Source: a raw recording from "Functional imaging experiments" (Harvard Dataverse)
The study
27 tethered flies, each expressing GCaMP6s and tdTomato in one mushroom body output neuron type (MBON03, MBON04 or MBON22), were each recorded in five 5-minute trials labelled alone, before, during, after-1h and after-2h. Housing and the presence of a second fly varied between flies.

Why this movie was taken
It is epoch 2 of 5 ("before") for a head-fixed adult female on an air-supported ball, single-housed and never given a second fly (inferred from "iso-alone"). It began about 7 min after epoch 1, the fly's control trial. There is no timed stimulus; walking is not shown. Three panels show one field of MBON22 (MBON-calyx) neurites: top, green, GCaMP6s (calcium); middle, GCaMP6s dF/F, black (0 or less) to pale yellow (2 or more), F0 being each pixel's 20th percentile, with dim pixels damped; bottom, magenta, tdTomato, calcium-insensitive. Single-plane two-photon, 0.386 µm/pixel, orientation unknown; 300 frames 1.00 s apart, each the mean of 8 raw frames, aligned on tdTomato and smoothed. Focal drift, deformation and bleaching are uncorrected, so changes shared with tdTomato may not be calcium. The authors excluded the first minute because laser onset might affect fluorescence.

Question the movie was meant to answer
How does calcium in MBON22 neurites behave over five minutes in a fly with no companion?

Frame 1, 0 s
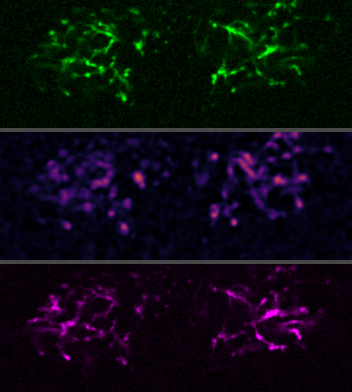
The neurites belong to MBON22, one large neuron per hemisphere whose dendrites lie in the main calyx, the posterior pedunculus and the ventral lateral horn, and whose axon ends bilaterally in the crepine (PMC4273437). In the calyx the projection neurons deliver mainly olfactory input to Kenyon cell dendrites, so MBON22 can read activity at the entrance to the mushroom body rather than in the lobes where most output neurons sample it. Synaptic drive depolarizes the neuron and lets calcium in; GCaMP6s reports that rise and decays slowly, so single spikes will not be resolved at one frame per second. tdTomato marks the same membrane-bound branches regardless of calcium. With no companion and no timed cue, the recording probes spontaneous or internally driven activity.

The optical section cuts two separate arbors, probably one on each side of the midline, leaving branch segments and varicose spots where neurites cross the plane. Their centres lie only about 70 µm apart, which is probably too close for the two calyces, so these may be bilateral axon terminals rather than dendrites; the field alone does not settle this. Both arbors begin with moderate dF/F along many branches and values of roughly 1 or a little more in scattered varicosities and a few segments, mostly in one arbor. Because dF/F compares each pixel with its own baseline, a hot spot may be a neurite unusually well placed in the section rather than one rich in calcium, and this falls in the minute the authors discarded.

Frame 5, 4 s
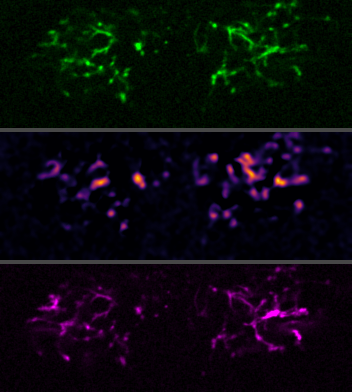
MBON22 probably loses calcium briefly in the lateral branches of both arbors and then regains it, while its brightest dF/F spots mainly report sampling. GCaMP6s relative to tdTomato falls by about a third within 2 s in the hooked lateral branch and lower varicosities of one arbor and in the lateral twigs of the other, then returns close to its starting level by 4 s. The early loss is why faint dF/F disappears from many branches. A similar fall opens this fly's first and third recordings, so laser onset is a likely cause, and waning calcium after earlier activity is the alternative.

The hot spots that strengthen between 3 and 4 s, to roughly 1.3–1.5, belong to medial branches, a curved branch and the varicosity between the arbors. These brighten in tdTomato and GCaMP6s together, so a focal step explains them well. They do not establish a bilateral activity burst.

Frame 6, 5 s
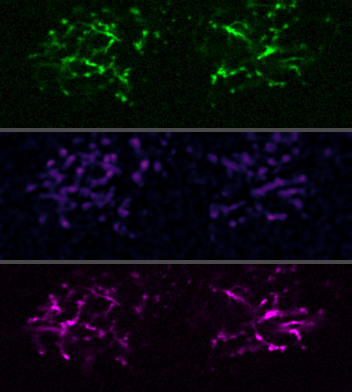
MBON22's strongest local signals collapse within a second in both arbors, but this is a change in which neurites are being sampled rather than a calcium burst ending. The hot medial segments and the isolated varicosity between the arbors fall from about 1.3–1.5 to roughly 0.5–0.7, losing about half of their GCaMP6s and about half of their tdTomato together. The thin loop that had appeared at 4 s fades in both channels, and other branches enter the section, especially laterally in one arbor. This strengthens the focal-step explanation for the 4 s rise.

There is no sign of calcium decay mixed in: in the lateral branches of both arbors GCaMP6s and tdTomato gain together, so their ratio stays the same. The weak, even dF/F that now follows the visible tdTomato branches is therefore mostly neurites better focused than in their baseline frames.

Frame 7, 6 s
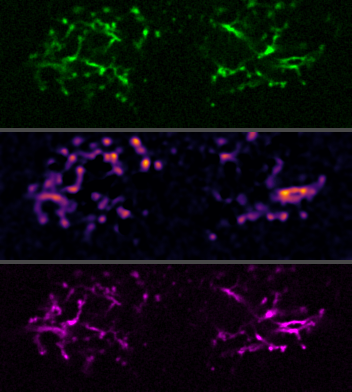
MBON22 probably begins to raise calcium in the lateral branches of both arbors, while the sampled section also swings onto them. Much of the new dF/F, about 1.5 on a lateral loop, is sampling: the loop's two parallel branches sharpen together in GCaMP6s and tdTomato, a lone medial spot emerges in both channels, and the thin arch over the neighbouring oblique branch vanishes from both.

A real gain is clearest where tdTomato hardly changes. The hooked lower branch of the loop gains about 60% in GCaMP6s with less than 10% more tdTomato, and the varicosities below it gain a third with none. In the other arbor the tips of the arched lateral branch gain about 40% in GCaMP6s against 11% in tdTomato. The rise within the same second in both arbors fits shared drive. Well-lit medial branches lose GCaMP6s and tdTomato together, so the rise is not arbor-wide.

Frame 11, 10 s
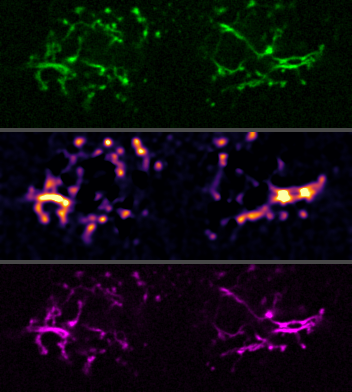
MBON22 keeps raising calcium in the lateral branches of both arbors over these four seconds, and a section sliding onto the same branches exaggerates it. GCaMP6s relative to tdTomato gains about 25–30% in each arbor between 6 and 10 s, with a small pause around 9 s. dF/F climbs to about 2 or more, the display limit, along the arched branch of one arbor and the lateral loop of the other.

The arch shows the mixture: its tdTomato rises by about half, its GCaMP6s doubles. The loop and its hooked lower branch are cleaner, because the loop gains about 45% in GCaMP6s for 8% in tdTomato and the hooked branch gains GCaMP6s while its tdTomato dims slightly. Sustained, shared input to both arbors fits, with GCaMP6s summing activity over seconds. The selectivity remains striking: the oblique and medial branches only fade in both channels together, so there is no sign of excitation there.

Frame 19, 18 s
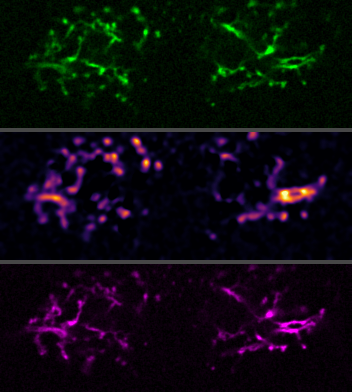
MBON22 holds its lateral calcium elevation for most of this interval, cresting in both arbors near 15 s, and has lost only a little of it by 18 s. From 10 to 15 s the arched branch and the opposite lateral loop stay near or above dF/F 2, and GCaMP6s relative to tdTomato stays high in both arbors with small shared fluctuations. By 18 s that ratio is down by roughly a tenth to a sixth, so modest calcium clearance after weakening drive has probably begun.

Most of the larger dF/F fall in the arch, to about 1.2–1.5, is the section sliding back: its tdTomato has dimmed by about a quarter and blurred. The ascending branch beside the central node, dimmed in both channels by 10 s, strengthens again in both, while the thin medial neurite of the other arbor fades. A sustained elevation of about ten seconds suggests continuing input rather than one brief burst.

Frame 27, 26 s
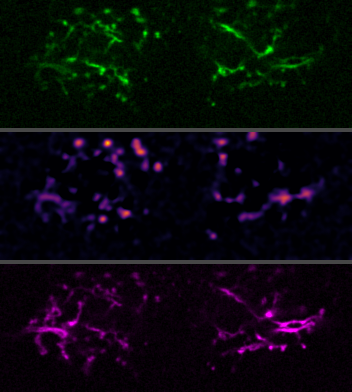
MBON22 loses calcium in the lateral branches of both arbors over these eight seconds, with GCaMP6s relative to tdTomato falling by nearly half. The arched branch falls from about 1.3 to 0.6 in dF/F and the opposite lateral loop from near 2 to about 1.2, yet both keep most or all of their tdTomato. The ascending branch beside the arbor's central node and the varicosities below the loop likewise keep their tdTomato while their dF/F largely disappears. Focus alone therefore explains this fall poorly.

The fall is uneven in time and matched between arbors: both dip by 21–22 s, partly recover at 23–24 s, then drop again by 26 s. That recovery argues against bleaching alone, and waning shared drive could produce it, though a laser-onset effect remains possible. Medial branches and peripheral varicosities do not join the decline; their GCaMP6s follows small tdTomato changes instead.

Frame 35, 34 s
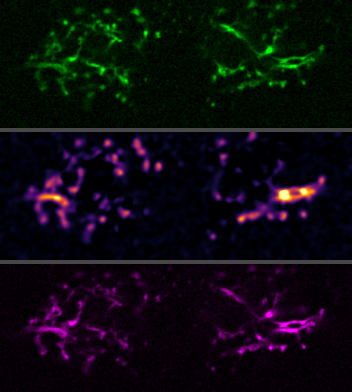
MBON22 raises calcium again in a matching set of lateral branches in both arbors. After a low point at 26–28 s, GCaMP6s relative to tdTomato doubles in both by 34 s. The lateral loop climbs from roughly 1 to above 2 in dF/F, and the opposite arched branch from about 0.5 to 1.5. The ascending branch and the varicosities below the loop, which had lost dF/F by 26 s, recover too. All keep nearly the same tdTomato shape, and the arch is even slightly dimmer, so focus explains this rise poorly and bleaching cannot.

The climb, with a small shared pause near 31 s, suggests building drive that reaches both sides together rather than one brief burst. Medial branches, the oblique branch and peripheral varicosities show no calcium gain, so drive, calcium handling or even neuron identity may differ between branches. A laser-onset effect is still possible this early.

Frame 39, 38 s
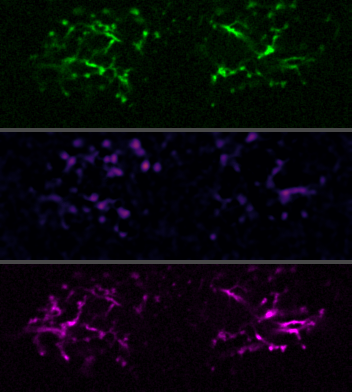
MBON22's lateral branches probably lose calcium rapidly in both arbors, ending the elevation that had built up by 34 s. The lateral loop and the opposite arch hold until 36 s. Over the next two seconds the loop falls from above 2 to about 0.6 in dF/F, and the arch from about 1.5 to 0.3. Most of this tdTomato-labelled membrane stays bright, including the arch, its descending twigs and the ascending branch beside it, so leaving the plane cannot explain the whole loss. A shared drive that stopped abruptly, followed by calcium clearance, fits a fall much faster than the climb; known GCaMP6s decay allows that speed.

The section also shifts: the loop's outline changes, part of the varicosity chain below it dims in both channels, and the oblique branch strengthens in both. Movement may therefore exaggerate the drop. Medial branches remain brightly labelled with little dF/F change, so the fall is concentrated laterally, but it still lies within the excluded first minute.

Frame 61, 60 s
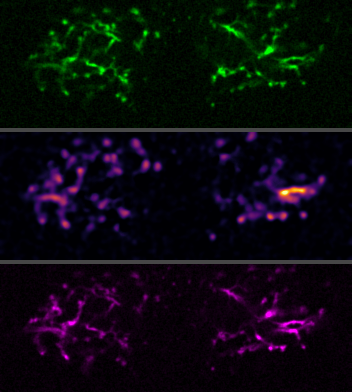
MBON22 raises calcium twice more in the same lateral branches of both arbors after a quiet spell. Both arbors are lowest at 44–46 s. GCaMP6s relative to tdTomato then more than doubles to a short peak at 51 s, when the lateral loop reaches about 1.6 in dF/F and the opposite arch about 1.1. It drops back by a quarter within two seconds, and climbs again, most steeply between 57 and 60 s, when the loop reaches about 2 and the arch roughly 1. The ascending and descending twigs and the varicosities below the loop follow each swing.

The section shifts briefly at 45 and 56 s, when the oblique branch and its thin arch gain in both channels and the loop dims in both. The hooked lower branch keeps its tdTomato throughout, yet its GCaMP6s triples between 45 and 60 s, which favours calcium. Medial branches only follow the section. Repeated rises on both sides suggest shared intermittent drive to one set of branches, and make a single laser-onset transient less likely, though this closes the excluded minute.

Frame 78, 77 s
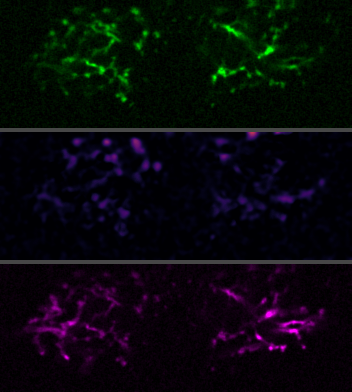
MBON22 sustains its lateral calcium elevation for about twelve seconds and then shuts it down in both arbors, now just beyond the excluded first minute. By 63 s the lateral loop is near 2 in dF/F and the opposite arch at about 1.4. Both dip by 65 s, rebound by 67 s, and reach the highest GCaMP6s relative to tdTomato at 71 s. Both lose about a third in the next two seconds and then decline more slowly to half by 77 s. The hooked branch and lower varicosities keep their tdTomato while their GCaMP6s halves, so neither sampling nor bleaching explains the loss, and the quick rebound fits pulsed drive summed by the slow sensor.

Several medial and peripheral varicosities have more dF/F at 63 s too, but some brighten in tdTomato by the same amount as the section moves, so nothing shows that the drive reaches them. Thick medial branches keep bright GCaMP6s throughout. Elsewhere, brain-wide activity tracks bouts of walking (PMC10168698), so walking or a related state could supply such bilateral drive, but neither is shown here.

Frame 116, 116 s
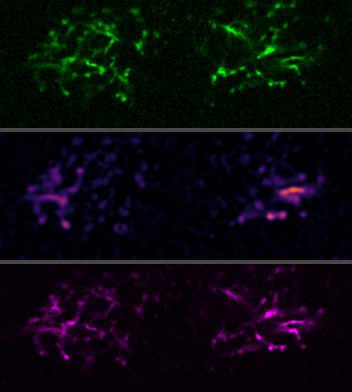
MBON22's lateral branches sink slowly to their lowest calcium at 106–107 s, then raise it abruptly in both arbors, well after the excluded minute, so a laser-onset response is an unlikely cause. The loop and opposite arch stay weak in dF/F from about 80 s and nearly silent by 103 s, although still clearly labelled by tdTomato. Between 107 and 113 s GCaMP6s relative to tdTomato triples on both sides within the same seconds. It dips at 114 s and recovers by 116 s, when the loop and the varicosities below it reach about 1.3 in dF/F and the arch about 0.9, its twigs following. tdTomato at 116 s closely matches 77 s, so sampling and bleaching explain the gain poorly.

Medial and peripheral varicosities do not join: their GCaMP6s keeps in step with tdTomato, including brief brightenings of the oblique branch near 79, 87 and 97 s as the section shifts. A slow decay followed by a rise over about six seconds fits drive that ebbs and then resumes. The lateral branches may be a distinct compartment of MBON22, or possibly another labelled neuron.

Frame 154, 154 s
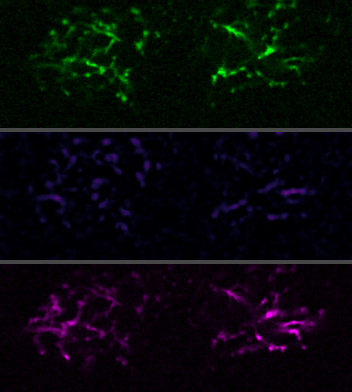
MBON22's lateral branches sustain this calcium elevation for about 30 s in both arbors, then lose it, the longest of the episodes so far. After a short shared dip at 118–119 s, GCaMP6s relative to tdTomato stays high from 120 to 137 s, steps down slightly at 138 s, and is still raised at 146 s. The loop and the opposite arch's ascending and descending twigs reach about 1.3-1.5 in dF/F near 129 s. From 146 to 152 s the ratio falls to about half its crest. tdTomato at 154 s closely matches 116 s while lateral GCaMP6s is clearly dimmer, so calcium clearance after drive wanes explains the loss better than sampling or bleaching.

Medial and peripheral varicosities gain dF/F between about 128 and 136 s, but some gain tdTomato equally, so they still show no calcium response. The weak, nearly even dF/F around 148 s likewise comes from a shift in sampled branches, added to lateral calcium that is still elevated. At 154 s medial branches keep bright GCaMP6s relative to tdTomato while the lateral branches dim. That could mean higher resting calcium there, or a second labelled neuron with a different sensor-to-tdTomato ratio.

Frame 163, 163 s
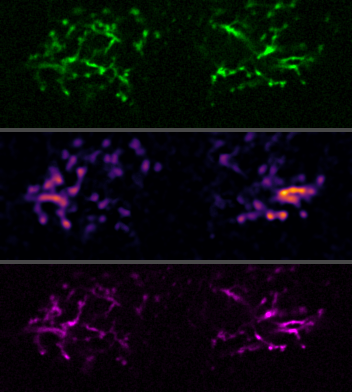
MBON22's lateral branches raise calcium again in both arbors after only a few low seconds, a shorter gap than the one before the last episode. GCaMP6s relative to tdTomato starts to climb at about 156 s and doubles by 163 s, when the loop and its lower varicosities reach about 1.5 in dF/F and the opposite arch and its twigs about 1.2. The steepest step comes in the last second or two, on both sides together. The hooked branch and lower varicosities double in GCaMP6s with almost unchanged tdTomato, so sampling explains this poorly.

At 155-157 s the oblique branch gains weak dF/F and the loop dims in tdTomato as sampled outlines shift, so this flicker is focal and hides the first part of the lateral rise in dF/F. Medial varicosities stay near 0.5 without a calcium response. The variable gaps fit irregular drive shared by both sides better than a fixed rhythm. Whether the lateral branches are a favoured compartment or a second neuron remains unresolved.

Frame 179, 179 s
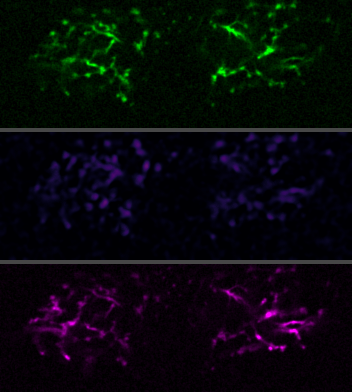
MBON22's lateral calcium steps down in both arbors, persists at a slightly lower, fluctuating level for about ten seconds, then drops sharply, probably because shared drive weakens but continues before pausing. GCaMP6s relative to tdTomato falls by about 30% by 167 s, then stays between 1.1 and 1.3 times its mean, with a small gain at 177 s. It then falls by more than a third to 179 s, leaving the loop at about 0.4 in dF/F. Simple GCaMP6s clearance would not produce that plateau. The loop, arch twigs and lower varicosities stay bright in tdTomato at 179 s while their GCaMP6s dims, so sampling or bleaching explains the loss poorly.

The opposite arch settles lower in dF/F, near 0.6-0.7, but its GCaMP6s changes by nearly the same fraction as the loop's, so the two sides share strength as well as timing. Medial varicosities show no calcium change, which leaves weak, nearly even dF/F across both arbors at 179 s. The thin arch over the oblique branch flickers in GCaMP6s and tdTomato together, so that faint medial signal is focal.

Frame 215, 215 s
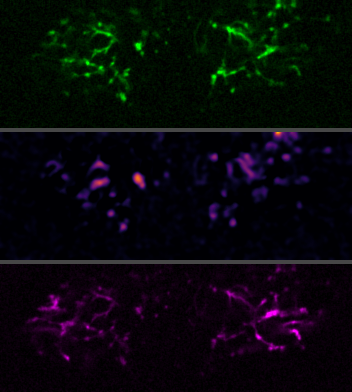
MBON22's lateral branches recover calcium within a second or two of the 179 s dip, stay active in both arbors for about 20 s, then lose it as the sampled section also shifts. By 185 s the loop and its lower varicosities reach about 1.2-1.4 in dF/F and the opposite arch and twigs about 0.8-1. Both ease slightly near 190 s and hold until 201 s while their tdTomato changes little. The quick return suggests that 179 s was a pause in ongoing drive rather than its end. GCaMP6s relative to tdTomato then falls in two steps, by about a quarter at 202-204 s and further between 208 and 211 s, to less than half its earlier level by 215 s.

From 206 s, new dF/F appears in the oblique branch and its thin arch, a curved medial branch of the other arbor, and a varicosity between the arbors, up to about 1.4. This is focal: all brighten in tdTomato almost in proportion to GCaMP6s, while the ascending branch and part of the loop fade from both channels. The lateral loss is real as well, because the loop's hooked lower branch stays bright in tdTomato with almost no dF/F.

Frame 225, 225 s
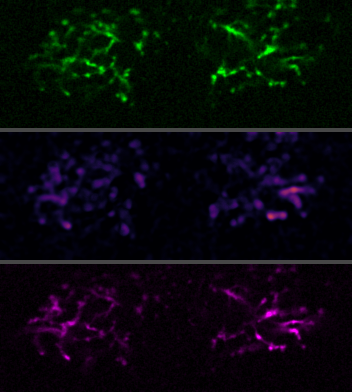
MBON22's lateral branches begin another calcium episode in both arbors, as the section drifts back toward its earlier position. They are lowest at about 218 s. From 215 to 222 s, dF/F fades gradually in the oblique branch, its thin arch and the other arbor's curved medial branch. The thin arch and a neurite between the arbors weaken in tdTomato while the opposite ascending branch returns, supporting a focal origin for the 215 s pattern. The varicosity between the arbors keeps its signal longest, then fades to about 0.7.

GCaMP6s relative to tdTomato starts to rise at 219–222 s and has doubled on both sides by 225 s, when the lateral loop and the varicosities below it reach about 1.2 in dF/F and the opposite arch and its twigs about 0.6. Refocusing contributes to dF/F, because the loop's upper branches sharpen in tdTomato. However, the hooked lower branch was already bright in tdTomato at 215 s and doubles its GCaMP6s, which favours renewed shared drive. The weak dF/F across other branches is residual focus change, since it follows their tdTomato.

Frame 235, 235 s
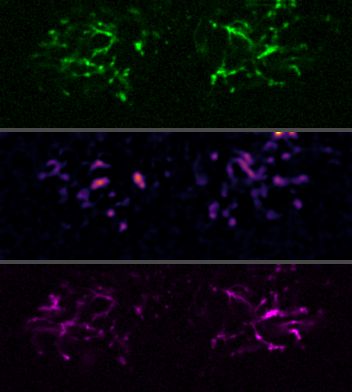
MBON22's lateral sector keeps its calcium raised in both arbors for about eight seconds, then probably loses some of it as the sampled section shifts abruptly. The loop and lower varicosities stay near 1-1.2 in dF/F through 232 s, while the opposite arch and its twigs strengthen to about 0.8-1 by 230-232 s. A dip at 228 s coincides with gains in the oblique branch, so it is probably partly focal rather than a pause in drive.

Between 233 and 235 s the pattern reverts to one like that at 215 s. The oblique branch, its thin arch and the varicosity between the arbors gain dF/F, while the loop's upper branches and opposite arch weaken in tdTomato too. Real calcium loss is likeliest in the hooked lower branch and the arch's descending tip, which stay bright in tdTomato while their GCaMP6s dims. Because the shift and fall coincide again, the speed of this offset cannot be trusted.

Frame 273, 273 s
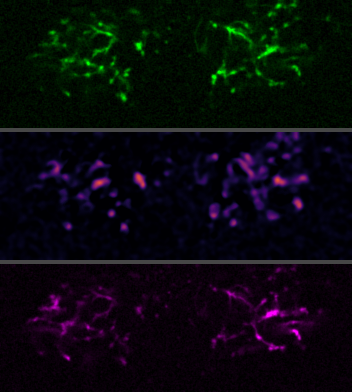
MBON22's lateral branches hold a partial calcium elevation, then go through one clear episode peaking at 254 s, fall nearly silent, and start another at 273 s, together in both arbors. GCaMP6s relative to tdTomato recovers slightly after 236 s and stays intermediate until 243 s. It is low at 245-249 s, nearly doubles to 254 s, and falls by more than half to 264 s. It stays low until 272 s and then jumps by about 70-80% within one second. At each peak the lateral loop, its hooked lower branch and the varicosities beneath gain dF/F, the brightest spots reaching about 1.2-1.4, and the opposite arch about 0.8-1, although the fractional gain is similar on both sides. tdTomato hardly changes across the last jump, so sampling and bleaching cannot explain it.

The section drifts back around 238-243 s, when the oblique branch and the varicosity between the arbors weaken in both channels and weak dF/F spreads over many branches. From 248 s onward these two hold signal whether the lateral branches are active or quiet, following their own tdTomato. Their elevation is therefore focal, and the lateral branches fluctuate separately from it. Intermittent drive shared by both sides still fits best.

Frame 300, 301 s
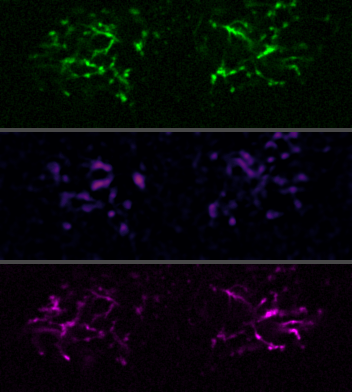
MBON22's lateral branches keep their calcium raised for about 13 s, lose it in both arbors, and are partly recovering when the recording ends. GCaMP6s relative to tdTomato peaks at 279 s, dips for a moment at 281 s, rebounds at 284-285 s and then falls steadily to less than half by 296 s. The lateral loop is nearly silent in dF/F by 292-296 s, and the opposite arch goes with it. The loop's hooked branch is still bright in tdTomato at 296 s but has lost more than half of its GCaMP6s, so sampling and bleaching explain the loss poorly. By 301 s the ratio has risen by about 50-60% in both arbors, so weak dF/F hides a real partial return; whether it would have grown is unknown.

The section shifts as well: the oblique branch, its faint neighbour and the varicosity between the arbors brighten at 288 s and dim at 292 s in tdTomato and GCaMP6s together. Their dF/F swing is therefore focal and gives no reason to link them to the lateral branches. Repeated pauses and returns, matched on both sides, favour intermittent shared drive.

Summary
MBON22 has dendrites in the calyx, posterior pedunculus and lateral horn, and an axon ending bilaterally in the crepine (PMC4273437). Synaptic drive presumably lets calcium in; GCaMP6s reports and smooths it over seconds. In this fly, calcium rose and fell irregularly in the lateral branches of two arbors, in step and by nearly the same fraction on both sides. Judged by GCaMP6s relative to tdTomato, it was high at about 8-20, 29-36, briefly at 51, 59-72, 110-147, 157-202 (with a short dip at 179), 224-233, 253-258 and 273-286 s. It was intermediate at 237-243 s and rising again at 301 s. Low spells included 39-46, 77-107, 211-221, 260-272 and 293-297 s. Swings were roughly 2.5- to 3.5-fold. Medial branches and peripheral varicosities showed no such calcium changes: their GCaMP6s kept in step with tdTomato as the section moved. Section shifts dominated the dF/F pattern at 0-5 s, inflated it until 18 s, and changed it again at 206-225 and 233-235 s. Shared, intermittent drive fits best, but its source is unseen.

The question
The movie answers partly. In this fly without a companion, MBON22 neurites were neither silent nor steadily active: lateral calcium rose on both sides for a few seconds to about 45 s at irregular intervals, and continued after the excluded minute. The best evidence is the fall from 71 to 77 s, the threefold rise from 107 to 113 s, the fade from 146 to 152 s and the one-second rise at 273 s, because tdTomato changed little while GCaMP6s changed strongly. This fly's other recordings show the same matched fluctuations in corresponding branches. One fly, with walking unseen, cannot show whether isolation or behaviour caused them.

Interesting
1. The active branches of both arbors rose and fell together with no measurable lag at one frame per second and nearly equal fractional size. Common input or brain state could synchronize two neurons. The arbors are only about 70 µm apart, so they may instead be axon terminals in the crepine, where each MBON22 reaches both sides. I am confident of the synchrony, not of the compartment. Tracing the labelled neurites, then bilateral imaging with walking recorded, would test this.

2. The neurites split into two sets on both sides: lateral ones that fluctuate, and medial ones that do not, although their GCaMP6s relative to tdTomato is about three times that of the lateral ones even at peak. The same division appears in this fly's first and third recordings. This could be a second labelled neuron with more sensor, neurites with saturated or chronically high calcium, or different compartments. The contrast is clear; its cause is not. Single-cell labelling and a calibrated calcium sensor would separate these.

3. Lateral dF/F peaks fell from above 2 before 71 s to about 1-1.5 later, but GCaMP6s relative to tdTomato peaked at similar levels to the end. Most of the apparent decline is therefore drift and fading of the label rather than adaptation. A modest true decline is not excluded, because the ratio also creeps up in the steady branches. In the first 2 s calcium signal fell by a third, as it also did at the start of two other recordings, which fits a laser-onset effect. A calcium-insensitive GFP control and a longer laser pre-exposure would test both.

